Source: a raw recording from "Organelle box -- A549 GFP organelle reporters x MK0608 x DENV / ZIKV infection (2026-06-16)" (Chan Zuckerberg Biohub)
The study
Live human lung adenocarcinoma cells (A549), each well with one GFP organelle marker and one mCherry virus reporter, are imaged in 3D on a spinning-disk confocal. Wells combine no infection, dengue or Zika virus with the replication inhibitor MK-0608 or its solvent, DMSO.

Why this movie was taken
It is one of 9 fields of well A2, the uninfected DMSO control; fields may overlap and are not independent replicates. Top left: GFP-TOMM20 (mitochondrial outer membrane), maximum projection that may not span the cells' whole depth. Top right: label-free phase, one plane. Bottom left: mCherry reporter pAL40, a dengue infection sensor; from general knowledge, such sensors are anchored in the endoplasmic reticulum and move into the nucleus when cut by the viral protease. Bottom right: merge, GFP green, mCherry magenta. Only 4 frames, at 0, 6, 12 and 18 h after the first; 0.353 µm per pixel. Cells can move, divide or detach unseen between frames. Fluorescence is reduced in size, with gamma 0.7 and fixed contrast; the brightest parts can saturate. Bleaching, drift and focus are uncorrected.

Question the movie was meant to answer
Without virus or drug, how do the mitochondria, the sensor's distribution and the cells look over 18 h, as a baseline for the other wells?

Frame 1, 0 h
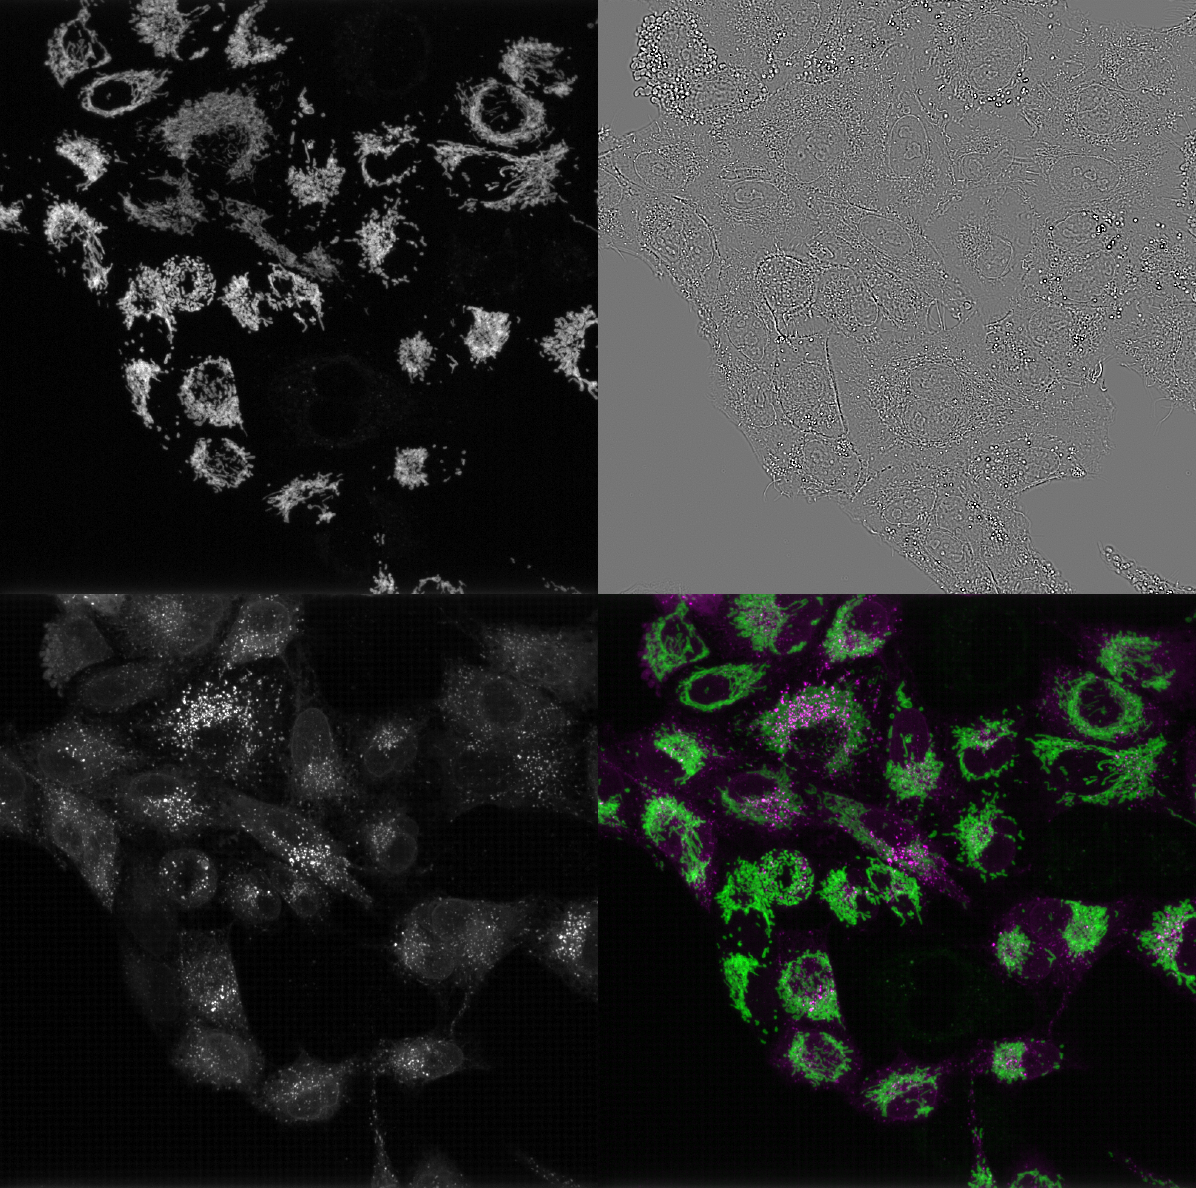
These A549 cells form a patchy epithelial sheet with free edges facing bare substrate, about a quarter of the field. Their mitochondria, outlined by GFP-TOMM20, a receptor of the outer-membrane protein import machinery, normally fuse, divide and travel along microtubules. The dengue sensor should stay tethered to the ER until viral protease releases it to the nucleus; with no virus here, the well asks how both markers behave by themselves.

At the start most cells are well spread and their mitochondria are mostly healthy in form: threads and short rods crowd around or to one side of the nucleus, extending as long filaments in some spread cells. One rounded cell is probably in mitosis: short mitochondrial pieces surround a central slot, roughly 4 by 10 µm, that excludes sensor as well as mitochondria, as an edge-on chromosome plate would, though no DNA marker confirms it. Two neighbouring cells are ringed by round knobs; on the free edge these bulge over bare substrate and hold sensor, so they are probably surface blebs.

The sensor fills the cytoplasm dimly, outlines many nuclei as a thin rim, as an ER anchor predicts, and gathers in bright juxtanuclear puncta. These are probably lysosomes or other degradative compartments, where mCherry keeps fluorescing [PMC3931630], but no marker confirms this. Some nuclei are as bright as their cytoplasm or slightly brighter, so faint nuclear signal alone cannot signify infection. Expression also varies: a large, flat cell within the sheet, apparently with two nuclei, is nearly dark for both reporters, so its mitochondria are unreported rather than absent.

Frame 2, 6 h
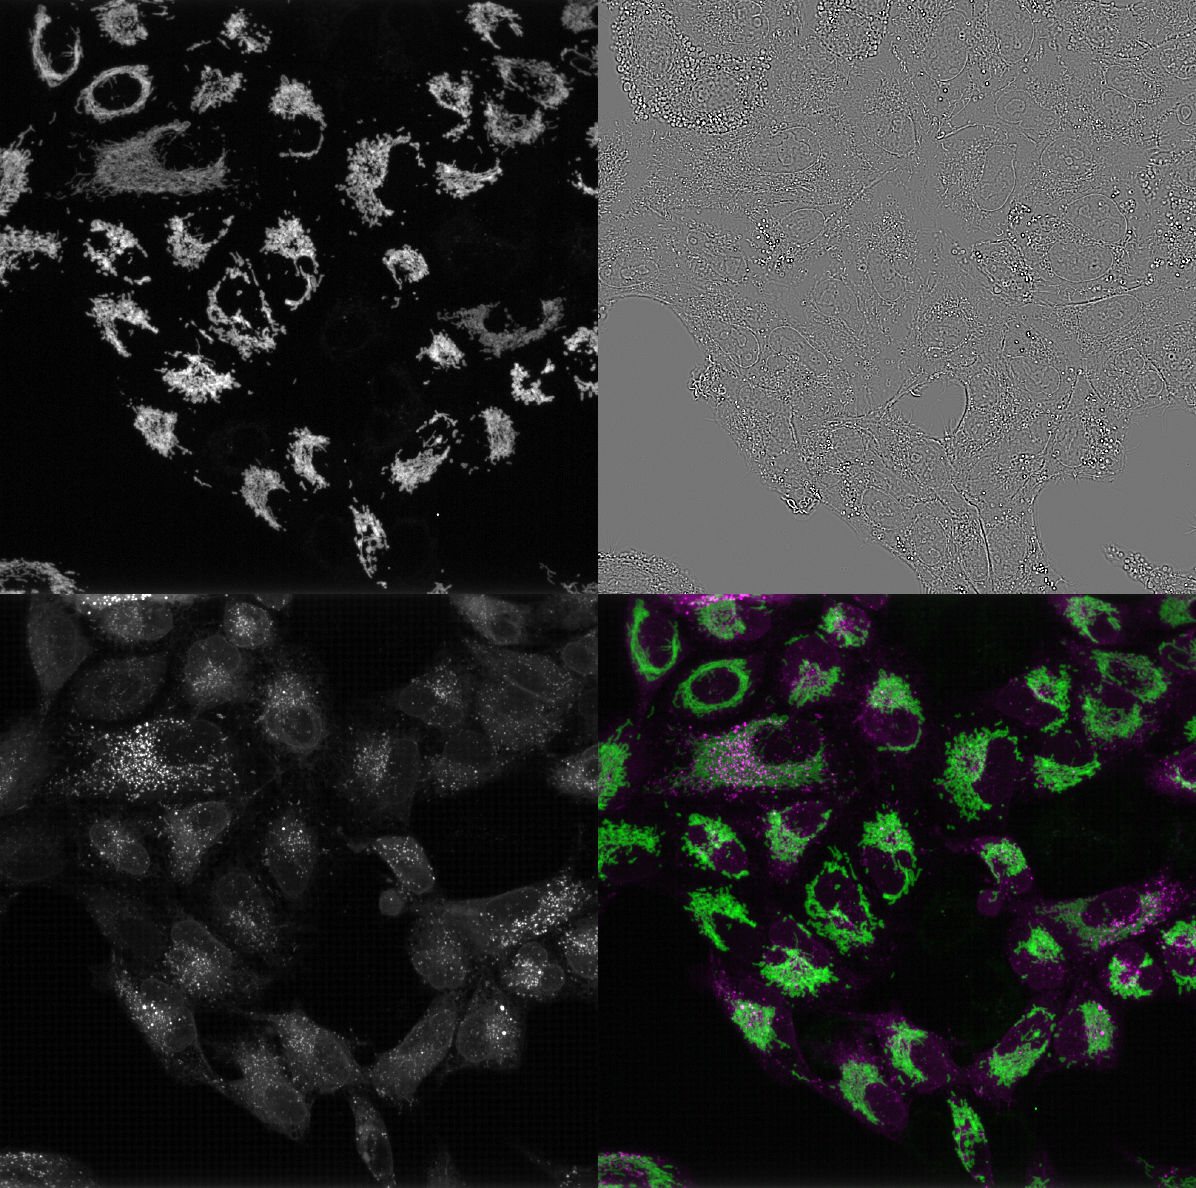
The uninfected cells keep rearranging without leaving the sheet. Most neighbours have changed places, a cell has entered the bare area at one corner, and bare substrate has fallen from about 23 to 17% of the field. A small gap, some 15 to 20 µm across, has opened where the large two-nucleus dark cell lay. That cell has therefore moved, contracted, divided or detached; smaller reporter-dark cells lie around the gap, but six hours hides the link. It also hides the fate of the rounded cell, whose disappearance could mean division, respreading or movement.

Mitochondria now often form a crescent or cap on one side of the nucleus, perhaps gathered by microtubules around an off-centre centrosome in polarised cells. Their threads persist. They look only slightly thicker overall, by roughly 7%, with a small loss of sharpness, so focus explains this as well as swelling does. One tapered cell has thick, clumped mitochondria with rounded gaps in the network and may be stressed.

The sensor still marks juxtanuclear puncta, densest in a large spread cell that is probably the one seen earlier. One compact cell lies beside an 8 µm sensor-filled body, perhaps a shed fragment. Both blebbing cells survive, with knobs around their whole margins. No nucleus stands out strongly above its cytoplasm, as expected without viral protease.

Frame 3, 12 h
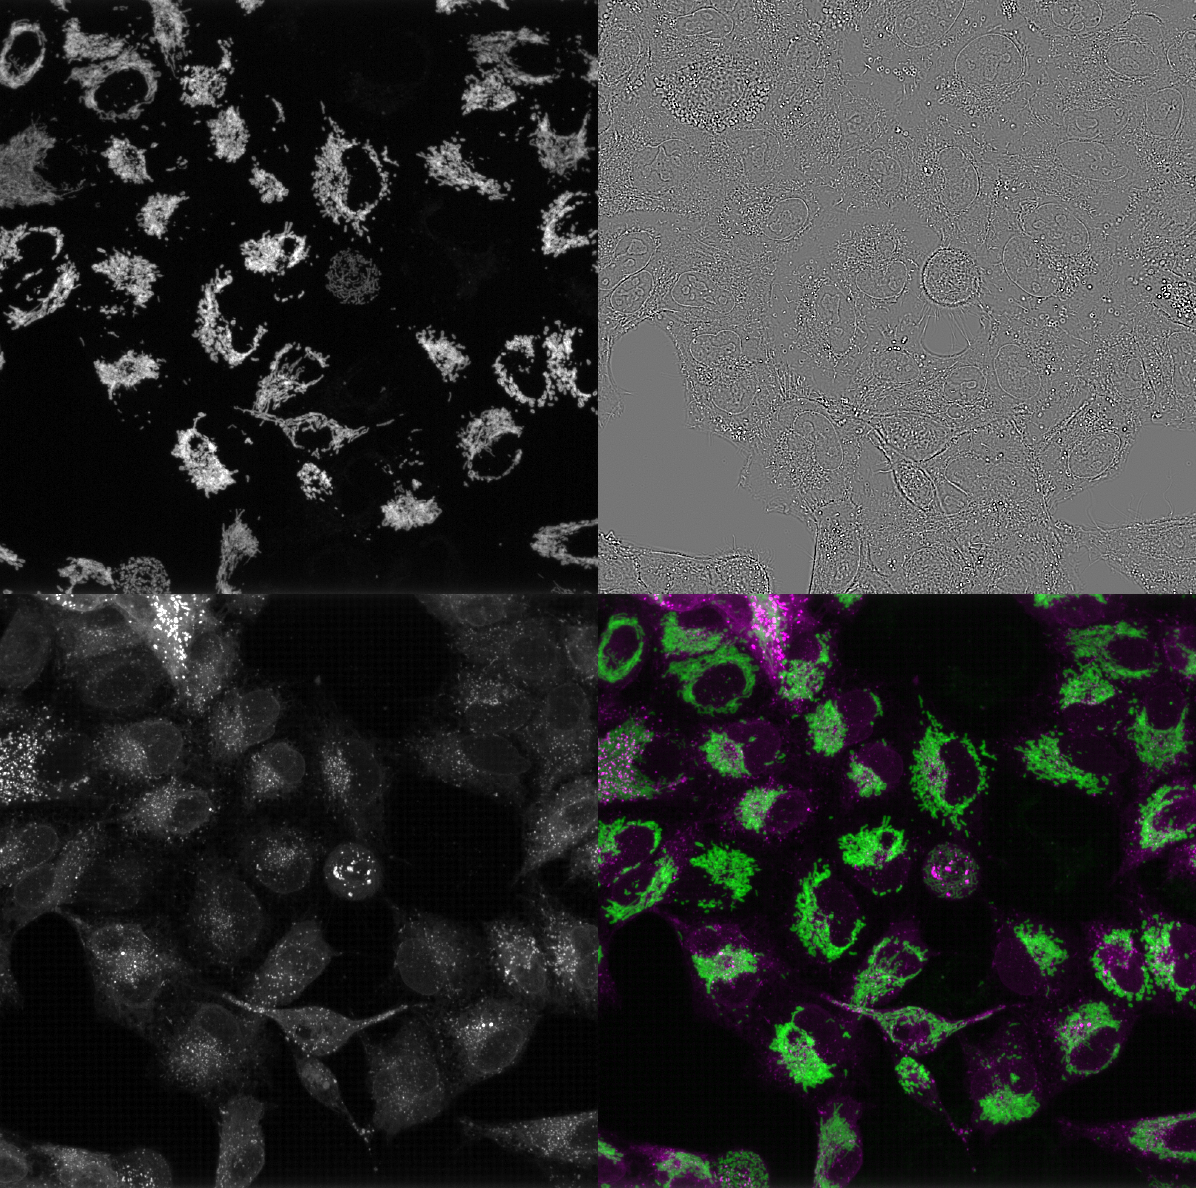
Two cells have rounded up, most likely for mitosis, while their neighbours stay spread. One, inside the sheet, has a smooth, sharp outline in phase; fine strands, probably retraction fibres, fan from it across a small bare gap to the far rim, so its own retraction probably opened that gap. The gap lies some 25 µm from the one at 6 h, whose site is now covered. In both rounded cells, short, separate mitochondria are distributed throughout the cell instead of capping a nucleus. In dividing cells generally, CDK1 activates the fission protein Drp1, helping share mitochondria between daughters [PMC7998912]. Without a chromosome marker, detachment or early death remains possible, though the fibres show the central cell still attached. Its sensor is clumped into a few bright bodies, much as in the rounded cell at 0 h, so rounding alone can change the pattern.

The sheet has also crept into bare substrate, roughly halving it to about 9% of the field. A spindle-shaped cell carries mitochondrial threads into its long processes, consistent with microtubule transport. A small tapered neighbour has clumped mitochondria and may be stressed.

Elsewhere, crescents and rods persist with no further thickening, which argues against progressive swelling. Sensor puncta remain juxtanuclear, with no nucleus strikingly bright. A very bright, punctate cell at the field margin, probably the one whose edge was already in view at 6 h, has extended further in.

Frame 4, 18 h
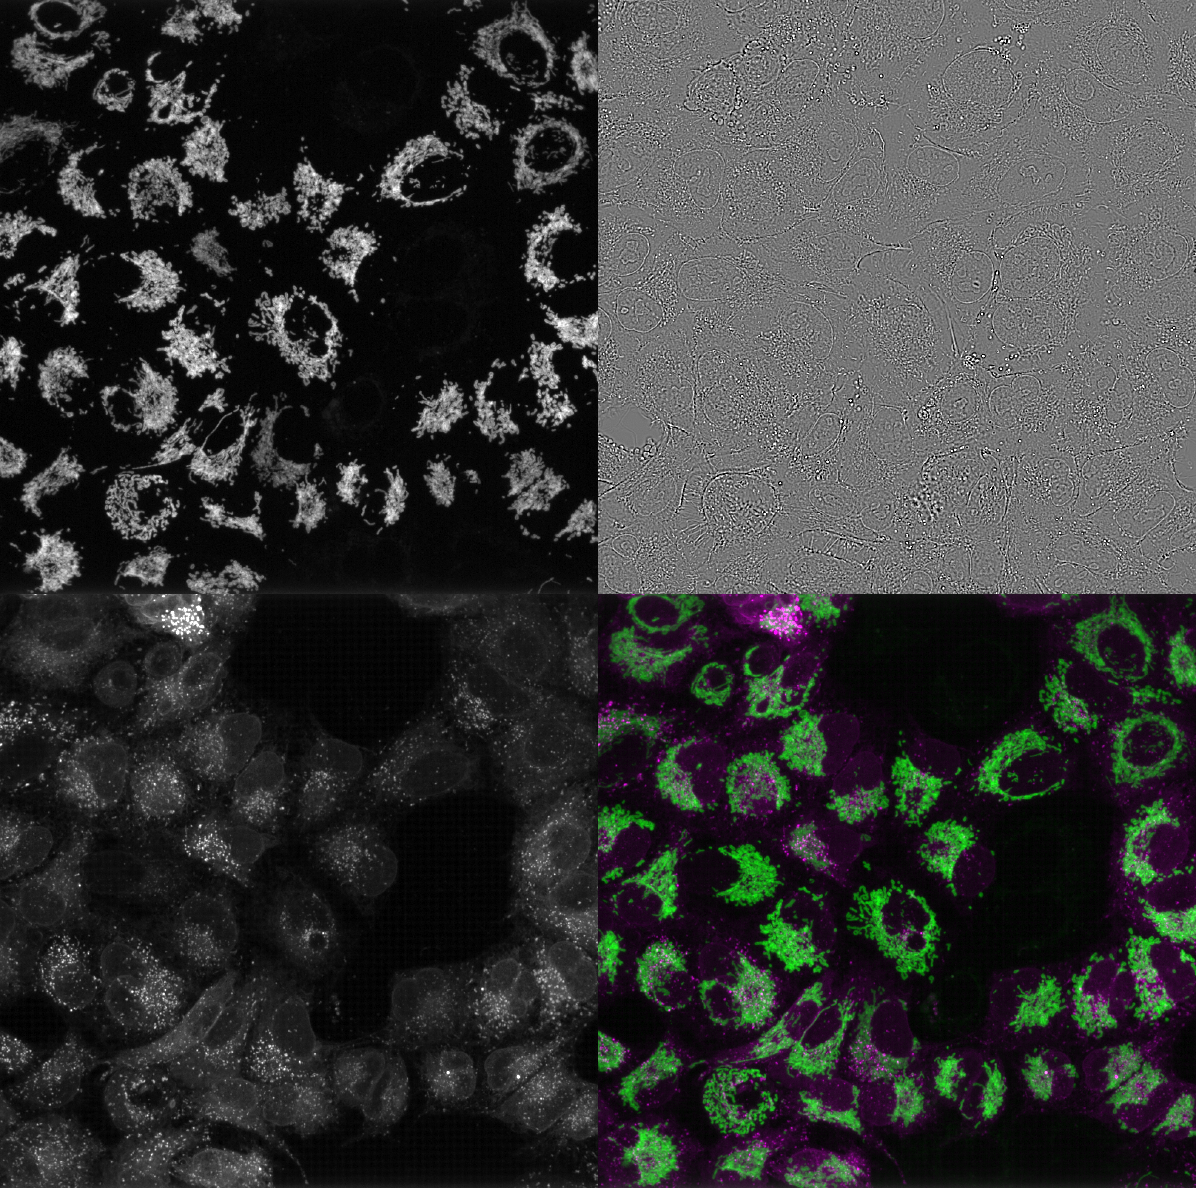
The sheet has nearly closed: cells have spread, migrated and probably divided into the bare substrate, leaving slivers that total under 1% of the field. TOMM20-labelled mitochondria cover about 24% of the field, up from 19% at 12 h, consistent with proliferation, although migration also contributes. Neither rounded cell from 12 h remains in place. Two cells with dim TOMM20 and bright sensor puncta could be daughters of the central one, but they lie about 70 µm apart and six hours hides the link. Another cell is probably in early mitosis: retraction fibres fan from its sharp phase outline, and its short, scattered mitochondria partly surround an irregular centre that also excludes sensor. Where the blebbing cell sat at 12 h there are now two small, compact cells, each about 14 µm wide, which could be its daughters or shrunken neighbours.

Crowded neighbours mostly keep their mitochondria as crescents beside the nucleus; others retain rings and long threads, with no general fragmentation. The large sensor-dark patches contain cells visible in phase, one apparently with two nuclei, so they are non-expressing cells, not gaps.

The sensor remains cytoplasmic and punctate, its puncta varying widely between cells, with no strikingly bright nucleus. The baseline is therefore a growing, heterogeneous sheet in which crescents, short mitochondria and puncta occur without virus.

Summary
Uninfected A549 cells grow, crawl and spread as an epithelial sheet while their mitochondria are repositioned, probably along microtubules. At 0 h the sheet has free edges; mitochondria form threads and short rods around or beside nuclei, and the sensor is dimly cytoplasmic, rims many nuclei as an ER protein would, and forms juxtanuclear puncta, probably degradative compartments. One rounded cell is probably in mitosis, with a central slot free of mitochondria and sensor. By 6 h most neighbours have rearranged, a small gap has opened where a large reporter-dark cell lay, and mitochondria often form crescents. At 12 h the bare areas have narrowed and two cells have rounded up, probably for mitosis, with short mitochondria spread throughout. In one, the sensor sits in a few bright bodies. By 18 h the sheet has almost closed, neither rounded cell remains in place, consistent with division and respreading, and another cell is probably entering mitosis; no division was seen to finish. Crescents, rings and threads persist without general fragmentation. No nucleus becomes strikingly bright with sensor, as expected without viral protease.

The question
Partly answered. All four frames show the baseline: mitochondria vary from long threads to crescents, rings and short rods, and the sensor remains cytoplasmic and punctate without strong nuclear accumulation. In one dengue-infected field imaged the same way, many nuclei are strongly bright by 12 h, a pattern these cells never approach. The sheet expands steadily, bare substrate falling from about 23 to 17, 9 and under 1% of the field, with no widespread death. The rounded cells warn that rounding alone can alter both markers. Faintly bright nuclei and non-expressing cells also limit scoring of single cells. The slight mitochondrial thickening after 0 h, about 7%, lies within the spread of other fields of this well and comes with slightly lower sharpness, so it is not evidence of swelling. Six-hour gaps hide divisions, deaths and identities, and one field cannot give rates or show solvent effects, nor can one infected field measure how infected wells differ.

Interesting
1. Some cells combine dim TOMM20 with abundant sensor puncta: a large cell probably present in all four frames, a few neighbours at 0 h and the central rounded cell at 12 h. This could reflect lineage, reporter dosage or greater lysosomal turnover. The pairing is clear in these few cells but is not a rule: a rough cell-by-cell comparison found no consistent link between the two signals here or in three other fields of the well. Measure both signals per cell, with LAMP1 staining and lysosomal inhibition.

2. Large cells nearly dark for both reporters persist within the sheet, forming broad patches at 18 h, and some seem to have two nuclei: one at 0 h, and a pair of nuclei in another dark patch in every frame. Joint silencing, loss of both constructs or contaminating parental cells could explain the darkness; failed cytokinesis could explain the nuclei. I am confident of the joint dimness, fairly confident of the paired nuclei, not of their origin. Stain DNA and membrane, then sort dark cells and test integrated DNA and transcripts.

3. Round knobs ring the margins of two cells at 0 and 6 h and one at 12 h. On a free edge at 0 h they bulge over bare substrate and hold sensor, which fits plasma-membrane blebs better than lipid droplets. The cells stay attached with threadlike mitochondria for hours, so this need not be death; by 18 h two small compact cells occupy the place. Blebbing is likely, its cause and outcome unknown. Film every few minutes with a membrane dye, annexin V and a myosin inhibitor.

